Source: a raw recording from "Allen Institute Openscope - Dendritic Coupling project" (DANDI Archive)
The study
Awake, head-fixed mice, free to run on a wheel, watched Gabor-patch sequences and natural movies while two depths of visual cortex were imaged at once with a dual-beam two-photon mesoscope. The collection was made to ask whether coupling between apical dendrites and cell bodies of pyramidal neurons depends on how well visual input matches predictions.

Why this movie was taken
It is one excerpt of many, not chosen for its content. Male mouse 634402 (Cux2-CreERT2;Camk2a-tTA;Ai93, 106 days), primary visual cortex, GCaMP6f in layer 2/3 pyramidal neurons (brighter when calcium rises with activity). Left: nominal depth 48 µm, aimed at apical dendrites, may include upper cell bodies. Right: 174 µm, aimed at cell bodies. A bright cell can ghost at the same spot in the other panel. Movies ran in their habitual forward direction: 'worms' 0.7-9.7 s, 'flower' 10.7-19.8 and 20.8-29.8 s, 'Touch of Evil' 30.8-39.8 s, 'flower' from 40.8 s; blank screen between. Running was recorded at about 13-32 s and after 38 s, up to 16 cm/s (2.1 s means). 160 frames over 42.56 s, each averaging 3 raw frames (11.2 Hz); motion-corrected and denoised; fixed contrast set separately per panel; scale not recorded.

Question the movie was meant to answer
Which structures at each depth change in brightness, when, and do any changes relate to the other depth, the movies or running?

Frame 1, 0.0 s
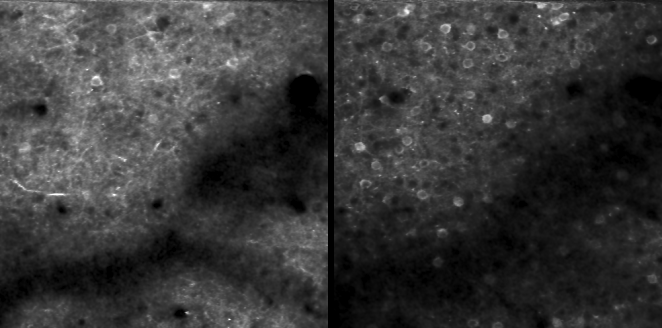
Layer 2/3 pyramidal neurons of primary visual cortex are filmed at two levels: the upper level, where their apical tufts branch, and the deeper one, where their cell bodies sit. In these cells, visual input from below arrives largely on basal and proximal dendrites, while the tufts collect much of the feedback from higher areas. Tuft calcium can rise with local synaptic input, dendritic spikes or action potentials travelling back from the soma, so comparing the depths asks how tightly the compartments are coupled when images match or violate prediction.

At this moment the screen is blank, the 'worms' movie is under a second away, and the mouse is not recorded as running. The deep cell bodies appear mostly as rings, because GCaMP6f fills the cytoplasm and is largely kept out of the nucleus. The shallow plane is a felt of fine processes, with a few cell bodies; the brightest has no obvious partner at the same spot below, so it is probably a real upper neuron. One long neurite stands out, either active or simply rich in indicator; one frame cannot separate these. Blood vessels form the dark holes and broad bands, and shading beneath them hides neurons in the deeper plane.

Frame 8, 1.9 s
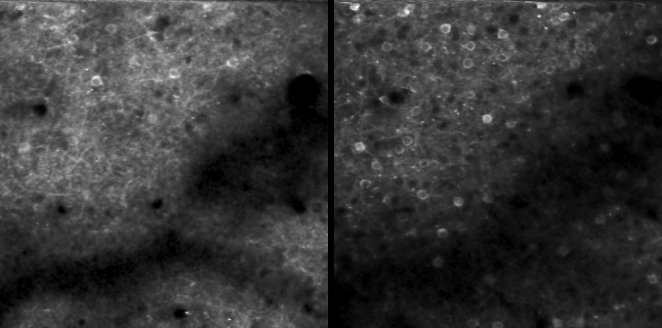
The long neurite in the shallow plane was carrying a calcium transient that was already ending, which settles the earlier question: it was active, not simply rich in indicator. It stays bright to 0.3 s, drops sharply by 0.5 s and is a faint thread by 1.1 s, a fall compatible with calcium clearance as reported by GCaMP6f. Several short segments nearby fade with it, so they are probably branches of one cell's tuft crossing the plane. The decline starts before 'worms' begins at 0.7 s, so the movie did not cause it. One distant deep soma fades over the same half-second, but both were caught mid-decline, so timing alone does not link them.

After movie onset, two somata at different edges of the deep plane light by 1.1 s, and the stronger decays through 1.9 s, probably following bursts of spikes. Its flash at the same spot in the shallow plane is most likely a ghost, not tuft coupling. From about 1 s the diffuse felt also dims, by roughly 9% at both depths by 1.9 s. The felt pools calcium from many labelled dendrites and axons, so many processes probably fall quieter together, though a blood-flow change could contribute. One onset cannot show that the movie drove any of this.

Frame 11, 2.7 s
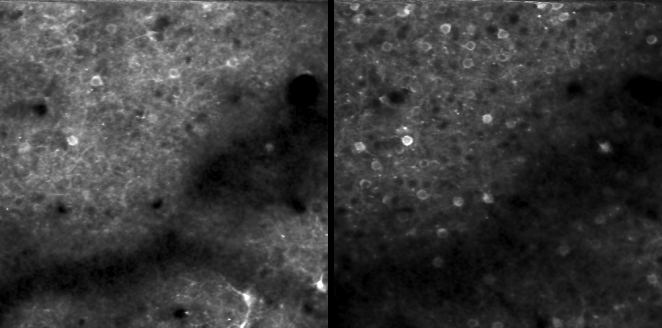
Two dendritic arbors in the shallow plane have become strongly active, while a separate set of deep somata has begun to fire. The first arbor is already faintly lit along its branches at 2.1 s and blazes by 2.4 s, with a thick process splitting into finer ones. The second, near the edge of the plane, starts by 2.4 s and is stronger at 2.7 s. Calcium rises across several branches at once, which favours back-propagating spikes or a broad dendritic spike over input at a few synapses. The wedge-shaped nodes are probably apical trunk branch points, though small upper somata are possible. No matching deep flare appears, but their somata may be displaced sideways, out of plane or shaded.

Among deep neurons, one soma brightens at 2.4 s and is intense at 2.7 s, and two others rise more modestly. The strongest two have round shallow counterparts that are probably ghosts. The diffuse felt recovers its loss at both depths over the same half-second, so a weak shared rise accompanies these strong local events. All this falls within 'worms' without recorded running, but one pass cannot prove visual drive.

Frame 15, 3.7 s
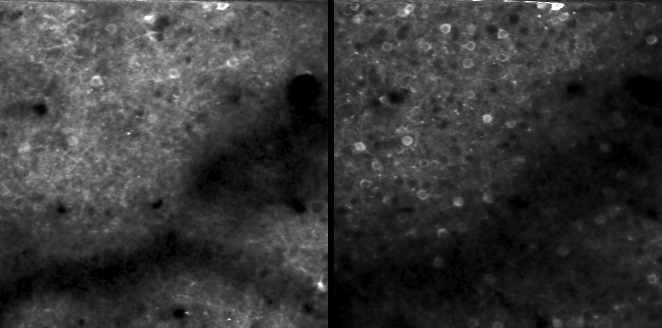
The cells active a second ago are now clearing calcium, while others take over, so strong firing in this patch is sparse and brief. The diffuse felt also dims again, by about 7% at both depths between 2.9 and 3.7 s, so a weak shared fluctuation runs beneath the turnover of individual cells. The first shallow arbor dims by 2.9 s and its branches are nearly lost by 3.2 s. The second stays bright through 3.5 s and weakens only at 3.7 s, so the two probably belong to different cells, the latter receiving longer or repeated drive.

The strongest deep soma peaks at 2.9 s, its nucleus-sparing ring swamped, then fades back to a ring by 3.7 s. Its round shallow counterpart fades in step, supporting the ghost reading. Another deep soma rises modestly around 2.9–3.2 s and falls again.

A soma at the deep plane's edge climbs from 2.9 s and remains intense, again with a probable shallow ghost. By contrast, a compact shallow structure beside a vessel lights by 3.5 s without a deep match, so it is probably a real upper dendrite or soma. 'Worms' continues without recorded running, so running onset does not explain this turnover.

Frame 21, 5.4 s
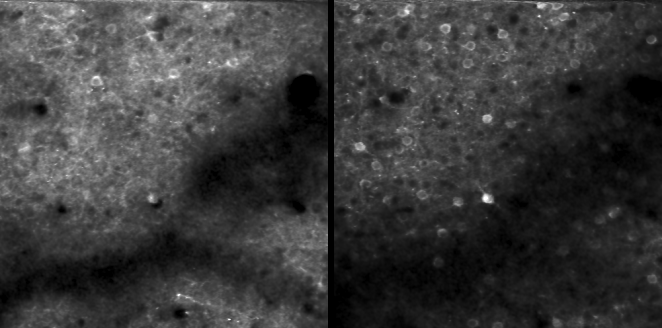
Calcium activity passes to another small set of cells, and two deep structures light in sequence. The edge soma and the compact upper structure beside the vessel lose most of their calcium signal by 4.0 s, while the second shallow arbor fades more slowly. An irregular deep structure on the far side of the vessel shadow, probably processes or a grazed soma, begins rising at 4.6 s, is strong at 4.8–5.1 s and is much weaker by 5.4 s. Short shallow segments light with it at 4.8 s: one lies at the same spot and may be a ghost, but its neighbour has almost no deep signal beneath it, so it is real upper dendritic calcium and a possible partner.

A soma at the shadow's near margin rises slightly at 5.1 s and is intense at 5.4 s, its proximal dendrite lit too, as expected if spikes invade that dendrite. The round flash at the same shallow spot is probably its ghost.

Also at 5.4 s, a thin, beaded shallow dendrite lights along its length, well away from that soma. The near-coincidence could mean shared input, a shared cell or chance; no connecting process is visible. 'Worms' continues without recorded running, so running does not explain this turnover.

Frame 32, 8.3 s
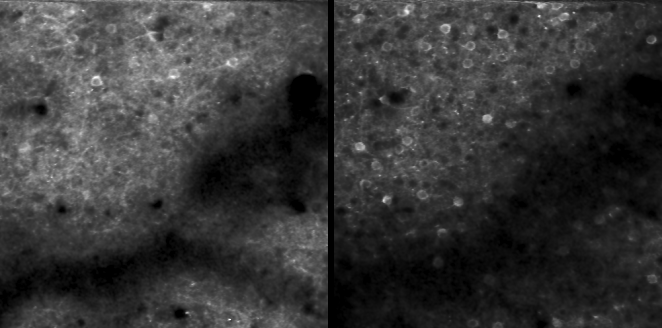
Activity moves on to new cells while the earlier pair recovers. The deep soma at the vessel-shadow margin dims steadily from 5.9 s and is nearly cleared by 7.0 s, its round shallow counterpart fading in step, which supports the ghost reading. The beaded shallow dendrite stays lit through 5.9 s, then falls sharply by 6.4 s.

At 5.9 s a short branching dendrite lights in the shallow plane. By 6.4 s a deep soma just beside it in lateral position is intense, with a proximal dendrite lit too, probably after a spike burst. The round shallow flash directly above is likely its ghost, but the branch is not. It could be that cell's own tuft, active before the main somatic rise, or a neighbour's dendrite; no connection is visible.

That soma declines by 7.0 s. At 7.8 s two other deep structures light, and only the lower soma remains visibly raised at 8.3 s. 'Worms' continues without recorded running.

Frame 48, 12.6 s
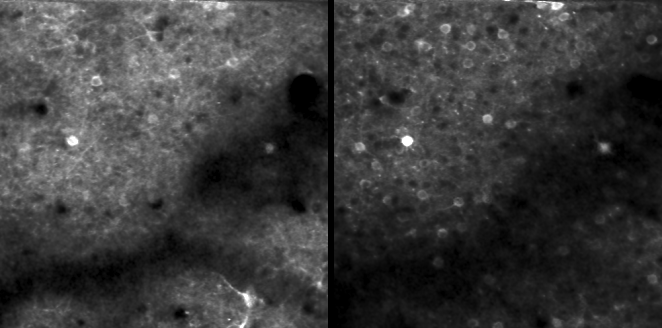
A near-quiet spell gives way to near-simultaneous firing, and several of the cells are those that fired early in 'worms'. The lower deep soma clears its calcium by 10.4 s. In the blank after 'worms', several deep structures light together, one to about five times its resting signal at 10.2 s, and are mostly down by 11.2 s. When 'flower' begins at 10.7 s, the diffuse felt is already slipping; it is about 7–8% dimmer at both depths by 11.2 s and regains all of it by 12.6 s, as it dimmed and recovered after 'worms' began. One deep soma flares at 11.8 s and is fading by 12.6 s.

Between 11.8 and 12.6 s, the deep soma that peaked at 2.9 s becomes intense again, its nucleus swamped, probably after a strong spike burst. The soma in the vessel shadow, the deep edge soma and the first branching shallow arbor, all active at 2.4–3.5 s, brighten again too. The round shallow matches are probably ghosts; the arbor has no deep match, so it is real dendritic calcium.

This set lights about 1.5–2 s after both onsets. Its first appearance came without recorded running, so running onset near 13 s is not needed to explain it; timing from movie onset fits better.

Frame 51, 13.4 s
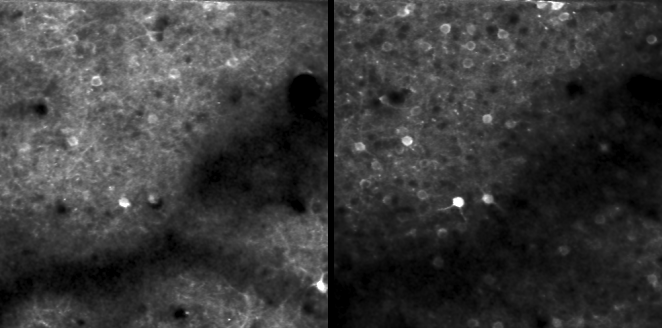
Firing passes from the cluster seen at 12.6 s to a neighbouring pair of deep neurons. The intense deep soma starts clearing calcium by 13.1 s and its nucleus-sparing ring is re-emerging at 13.4 s, while its shallow counterpart fades in step, as a ghost would. The soma in the vessel shadow also fades, and the branching shallow arbor loses most of its signal by 12.8–13.1 s.

One deep soma rises slightly at 12.8 s and is intense by 13.1 s, with two proximal dendrites lit, probably because a spike burst invades them. Its neighbour, the shadow-margin soma that fired at 5.4 s, rises more modestly at 13.1 s, perhaps through shared input. Both have probable shallow ghosts.

At the shallow plane's edge, the second arbor of 2.4–4.0 s lights strongly again from 12.8 s through its compact node and tapering process, once more just after the first arbor. The deep plane shows no comparable flare there, so this is probably an upper soma or thick dendritic node.

These rises straddle the coarse running onset, but the arbors kept the same order without running in 'worms', and many cells stay steady, arguing against a uniform arousal effect.

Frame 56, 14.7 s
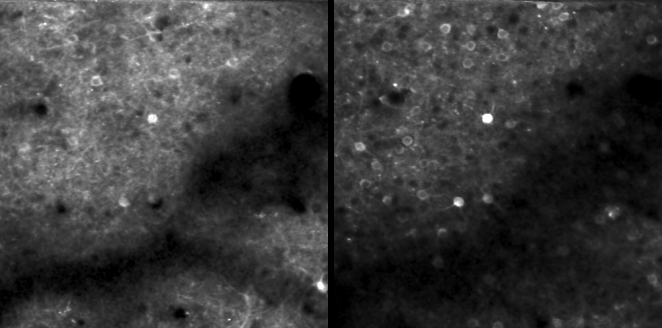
Firing moves from the neighbouring deep pair to another deep neuron. The pair is not synchronous: the second soma keeps gaining calcium until about 13.9 s and then dims, while the first stays intense through 14.2 s and weakens more slowly, so it probably fired longer or harder. The soma active before them is a nucleus-sparing ring again by 13.9 s. Another deep soma rises slightly at 14.5 s and is intense by 14.7 s, probably after a spike burst; its round shallow match is likely a ghost.

In the shallow plane, a small branched dendrite across the vessel lights from 13.9 s and fades by 14.7 s without a deep match, while the second arbor at the edge dims only late. At 14.7 s the irregular deep structure and the short shallow segments beside it brighten together, as they did at 4.8 s, each time about 4 s after a movie began. The displaced segment again has almost no deep signal beneath it, so it is not a ghost. Repeating as a pair makes one cell or shared input more likely, though no link is visible.

With 'flower' and running both under way, strong events turn over cell by cell, while the diffuse felt lifts by about 4% at both depths.

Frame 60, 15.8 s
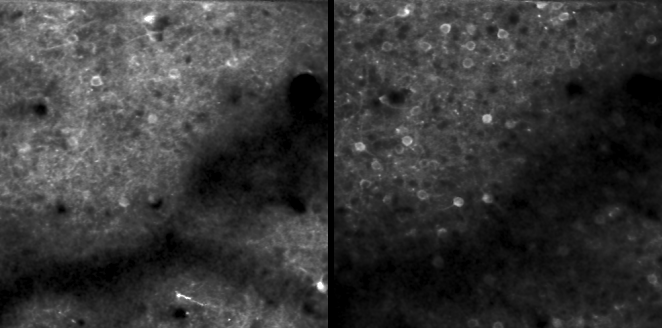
Calcium is clearing from the deep neuron that dominated at 14.7 s. Its soma drops fastest by 15.0 s, then declines more slowly and is still slightly raised at 15.8 s. Its round shallow counterpart is almost gone by 15.3 s, as expected of a ghost. In the earlier pair, the brighter soma keeps fading, but its neighbour at the shadow margin rises again at 15.0 s, peaks near 15.3 s and falls, probably after a few new spikes. This further separates their firing. Another deep soma rises modestly at 15.8 s, still ring-like.

Across the vessel, the beaded shallow dendrite that lit at 5.4–5.9 s emerges at 15.0 s, is intense by 15.3 s and stays lit, again nearly 5 s after a movie began and with no deep match. This is real dendritic calcium, but its soma may be shaded or out of view, so local and back-propagated signals cannot be separated. The irregular deep structure and the short shallow segments both lose most of their signal by 15.3 s, as expected of a linked pair. The compact shallow structure beside the vessel, seen at 3.5 s, lights again at 15.8 s. The diffuse felt sinks back at both depths while 'flower' and running continue, so running does not hold it up.

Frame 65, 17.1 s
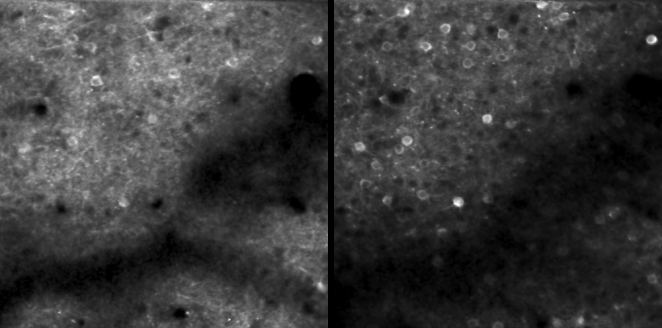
Firing passes through three deep neurons in turn, each with its own time course. One soma, a nucleus-sparing ring at 16.1 s, is intense by 16.3 s, then clears its calcium and is close to a ring again by 17.1 s; it is the soma that peaked at 2.9 and 12.8 s, now firing at another moment of the movie. A second, the brighter cell of the earlier pair, was still raised and climbs again from 16.3 s to a peak at 16.9 s, suggesting new spikes added to leftover calcium; its neighbour fades meanwhile. An edge soma lights at 16.6 s and stays intense from 16.9 s. All three have round shallow matches that brighten in step, probably ghosts.

The beaded shallow dendrite across the vessel loses most of its signal by 16.1 s and nearly all by 16.6 s. The compact structure beside the vessel is also gone by 16.3 s, so both events ended before the main somatic rises. No deep partner emerges for either. During 'flower' and running, the diffuse felt rises by about 6% at both depths from 16.1 to 17.1 s, a weak shared increase under the sparse somatic firing.

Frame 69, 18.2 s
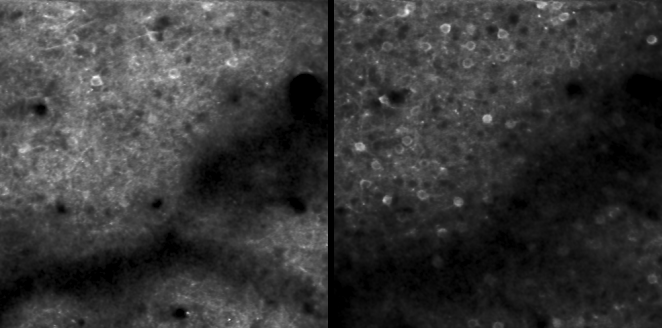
Firing shrinks to one main deep neuron while the three cells active before 17.1 s clear their calcium. The brighter soma of the earlier pair has already dropped steeply by 17.4 s, another is a plain nucleus-sparing ring by 17.7 s, and the edge soma fades more gradually. Their different decay courses probably reflect different amounts or timing of spiking. The newly active soma rises at 17.4 s, peaks at 17.7 s and is much weaker by 18.2 s, as after one short burst; its round shallow match is probably a ghost. It is the lower soma that lit at 7.8 s, again about 7 s after a movie began.

In the deep plane, a triangular node with a beaded process lights near a vessel, starting faintly at 17.4 s, peaking at 17.7 s and nearly gone by 18.2 s. It is probably a proximal dendrite or a grazed soma, and no matching shallow dendrite lights. A neighbouring cell against the vessel brightens modestly at 18.2 s.

'Flower' and running continue, yet the strong events remain confined to individual cells and the diffuse felt sinks back by about 5%.

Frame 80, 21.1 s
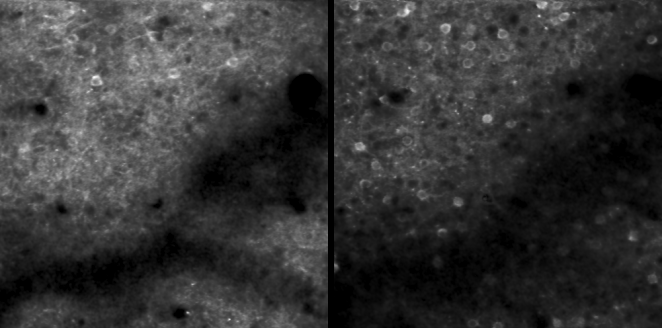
Activity hands over again, and two small deep structures rise and fall together. A deep edge soma is intense at 18.7 s and mostly cleared by 19.3 s; its round shallow match does the same, probably as a ghost. Another deep soma stays lit through 19.3 s, then returns to a ring.

A compact deep structure brightens from 18.7 s, and a second, well apart, joins it by 19.0–19.3 s. Both dip at 19.5–19.8 s, rebound at 20.1 s and are nearly gone by 20.6 s. The same two lit together in the previous blank, near 10 s, which favours shared input or processes of one cell over chance. Beside a vessel, a shallow structure also lights at 19.3 s, close to the second but slightly offset, so ghosting and a real link both remain possible.

Across the vessel, a deep soma that lit with them near 10 s flickers at 19.0 s, rises again to a peak at 20.3 s in the blank and is clearing at 21.1 s, after 'flower' restarts.

The diffuse felt sinks through the blank and is about 8% below its usual level at both depths by 21.1 s, while a deep edge soma, also lit just after 'worms' began, lights 0.3 s after restart. Onset is thus answered by a shared dimming and by this one cell, with running continuing.

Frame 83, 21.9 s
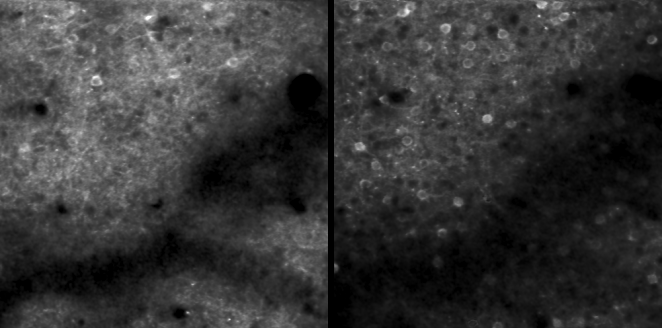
The patch falls to its quietest state so far, although one deep edge soma fires and a shallow structure lights at the end. The diffuse felt is 7–9% below its usual level at both depths at 21.4–21.7 s and starts to recover by 21.9 s. A dip has now followed all three movie onsets, so a shared response to onset is likely; reduced activity in many processes or a blood-flow change could produce it. The deep soma across the vessel, which peaked in the blank, keeps clearing its calcium and is barely distinguishable by 21.7 s.

The deep edge soma peaks at 21.4 s, 0.6 s into the repeated 'flower'. It fired at the same delay in 'worms' and, more weakly and later, in the first 'flower', so it probably responds to onset itself.

Beside a vessel in the shallow plane, the compact structure seen at 3.5 and 15.8 s is unremarkable through 21.7 s and strongly lit at 21.9 s. No deep soma flares at the same spot, so this is probably real calcium in an upper dendritic node or small soma, not a ghost.

One deep ring-like soma brightens slightly by 21.9 s, too little to infer a burst. Running continues throughout.

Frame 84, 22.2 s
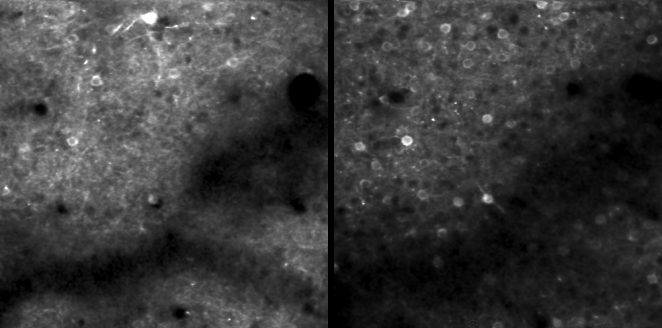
The quiet ends with a near-synchronous rise in one shallow cell, two deep neurons and the diffuse felt. The felt gains about 12% at both depths between 21.7 and 22.2 s, so many processes across the patch probably become active together, although most somata show no flare. In the shallow plane, the structure beside the vessel now blazes through a thick node and processes on both sides. A small spot at the same place in the deep plane rises in step, probably its ghost. This is probably an upper soma or apical branch node with its dendrites, filled by back-propagating or dendritic spikes.

One deep soma goes from a nucleus-sparing ring to intense; it is the one that was intense at 2.7 and 12.6 s. The other is the shadow-margin soma, which fired at 5.4 and 13.9 s and now lights with two opposite dendrites, as expected if a spike burst invades them. Their round shallow matches are probably ghosts.

The rise falls about 1.4 s into the repeated 'flower'. Clusters including the first deep soma came 1.5–2 s after the two earlier onsets, one in 'worms' without running, so time from onset explains them better than 'flower' content or running. The two shallow arbors stay dark, so the ensemble is not fixed.

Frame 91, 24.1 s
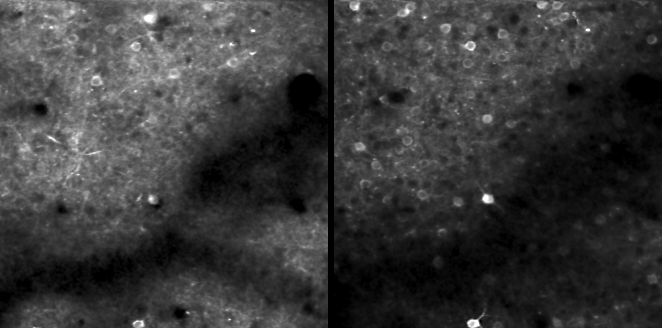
Activity passes from the 22.2 s cluster to a new set of cells. The upper cell beside the vessel loses calcium from its fine processes by 23.0–23.6 s, while its thick node stays raised. Thin dendrites, with more membrane per volume, could clear calcium faster, but the node's signal exceeds the display range until about 23.6 s, so its early decay is hidden. The ring-turned-bright deep soma peaks around 22.5–22.8 s and is close to a ring again by 23.6 s. A line of short shallow segments peaks with it at 22.8 s, slightly after the upper cell's processes, and differs from it in shape, so these may be its dendrite rather than a ghost, though no link is visible.

The shadow-margin soma dips near 23.0 s, then becomes intense by 23.6 s, probably from renewed spiking. Over the same time, a shallow arbor with several spreading branches lights, and a short segment beside that soma's ghost brightens. Either could be its tuft or another cell's.

By 24.1 s, two more deep somata are bright, one across the vessel with a dendrite lit. This staggered recruitment during 'flower' and running still involves few cells.

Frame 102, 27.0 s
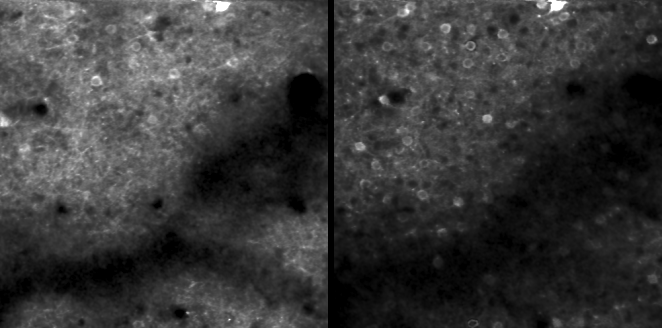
Activity passes from the shadow-margin soma to a neighbouring deep pair, then to an edge cell. The shadow-margin soma clears its calcium by 25.2 s. The spreading shallow arbor fades with it, and the short segment beside its ghost is gone too, so either could still be its tuft, though shared timing is weak evidence. The deep edge neuron across the vessel, bright at 24.1 s, stays intense to about 26 s, a longer discharge than most here.

One deep soma, only modestly raised at 24.1 s, is intense from 25.2 to 26.0 s and a nucleus-sparing ring again by 26.5–27.0 s, probably after a spike burst. Its neighbour rises more weakly at 25.7–26.0 s and falls with it, so shared input is possible. A forked shallow dendrite near the shadow lights over 24.9–26.0 s with only a faint deep echo and no deep soma; its soma may be shaded.

By 26.0 s the edge soma that was active at 3.5 and 12.6 s flares again, its shallow match probably a ghost, and a shallow structure at another edge lights with no deep partner. At 27.0 s a deep soma against a vessel brightens. 'Flower' and running continue without a shared rise.

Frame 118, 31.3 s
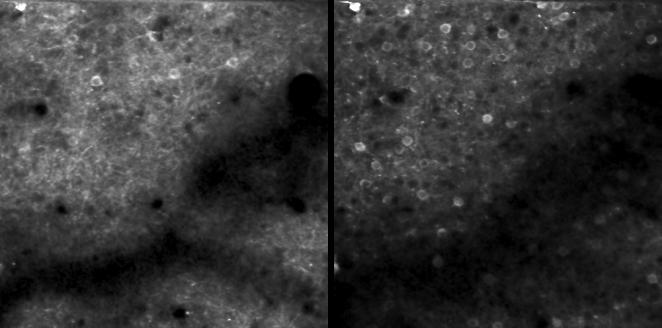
Activity dwindles to scattered dendritic and somatic events as 'flower' ends, then two edge cells light early in 'Touch of Evil'. The deep soma against the vessel loses calcium by 27.8 s and the shallow edge structure is dark by then; the bright edge soma returns to a ring by about 28.6 s.

By 27.6 s a deep ring becomes intense, then largely recovers by 28.4 s, suggesting a short burst. At the same moment a thin shallow dendrite and scattered bright spots light together, probably one tuft crossing the plane repeatedly. One spot lies over a brighter deep process and is probably its ghost; others have no deep match and are real. Most fade by 28.4 s. The deep soma of 14.7 s flares again at 28.1 s.

A short shallow dendrite lights beside an upper soma at 29.2 s and fades by 31.3 s without that soma flaring. By 30.0 s, in the blank, one deep soma rises modestly.

At 31.3 s two deep edge somata are lit, the stronger with a probable shallow ghost. They are the pair that lit just after 'worms' began, again about 0.5 s after onset. The diffuse felt dims by about 9% at both depths over the same half-second, so this onset too brings a shared dip and onset-timed cells, with running still recorded.

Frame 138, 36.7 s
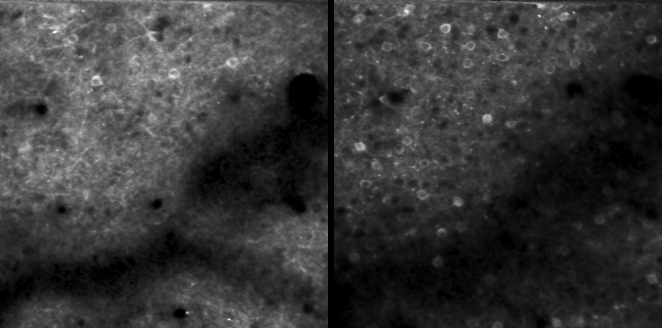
Activity thins to one clear somatic event and a few dendritic ones as running stops. Of the two edge neurons, the stronger has lost most of its calcium signal by 32.1 s, its shallow ghost with it, while the weaker is still raised then and gone by 33.2 s. The diffuse felt recovers from its dip by 32.9 s.

A deep neuron in the vessel shadow, at most faintly visible before, is intense by 34.8 s, still bright at 35.9 s and nearly cleared by 36.7 s. It probably fired a burst, perhaps with later spikes sustaining the calcium; the faint round shallow match is likely its ghost.

In the shallow plane, several short dendritic segments light from 34.8 s, the strongest peaking at 35.3–35.6 s, fading by 35.9 s and nearly gone by 36.1 s. They overlap the deep neuron's discharge but lie far from it and have no deep somatic match, so shared timing is weak evidence, and local input or spikes from an unseen soma both remain possible. At 36.7 s other fine segments brighten elsewhere.

'Touch of Evil' continues throughout. Quiet after running ends at about 32 s could reflect lower arousal, but neurons also fired repeatedly during 'worms' without running, so stillness alone does not explain it.

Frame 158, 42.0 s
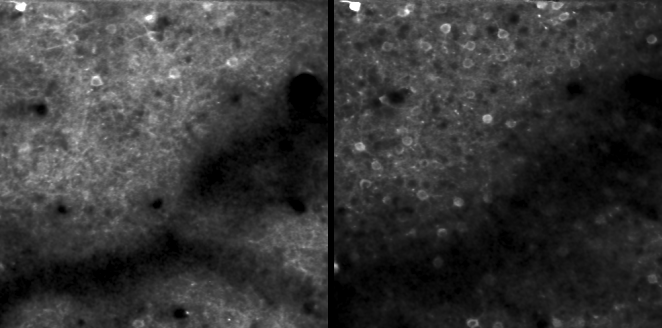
Spiking picks up again in scattered neurons around the renewed running, then passes to other cells as 'flower' returns. A deep soma in the vessel shadow rises modestly at 37.5 s. Two others are intense at 38.5 s, one near the plane's edge and one central. At 39.3 s two more flare, each with a process lit, probably because spikes invade it; one is the edge neuron across the vessel that was intense at 24.1 s, now firing in 'Touch of Evil'. By 40.2 s three of the four are close to rest, while that edge neuron keeps about half its signal. The round shallow matches are probably ghosts. Segments of the long neurite seen at 0.0 s relight at 38.3 and 39.9 s without a traceable soma.

By 41.2 s three deep edge somata are lit. Two are the onset-timed pair of 'worms' and 'Touch of Evil', about 0.4 s into 'flower', and stay bright at 42.0 s; the third clears. The diffuse felt dips by about 5% at both depths by 41.8 s, as after every earlier onset.

The upper structure beside the vessel brightens without a strong deep match by 41.5 s, 0.7 s into 'flower', earlier than its rise at 1.1 s into the previous pass, so the phases match only loosely. Running accompanies both passes.

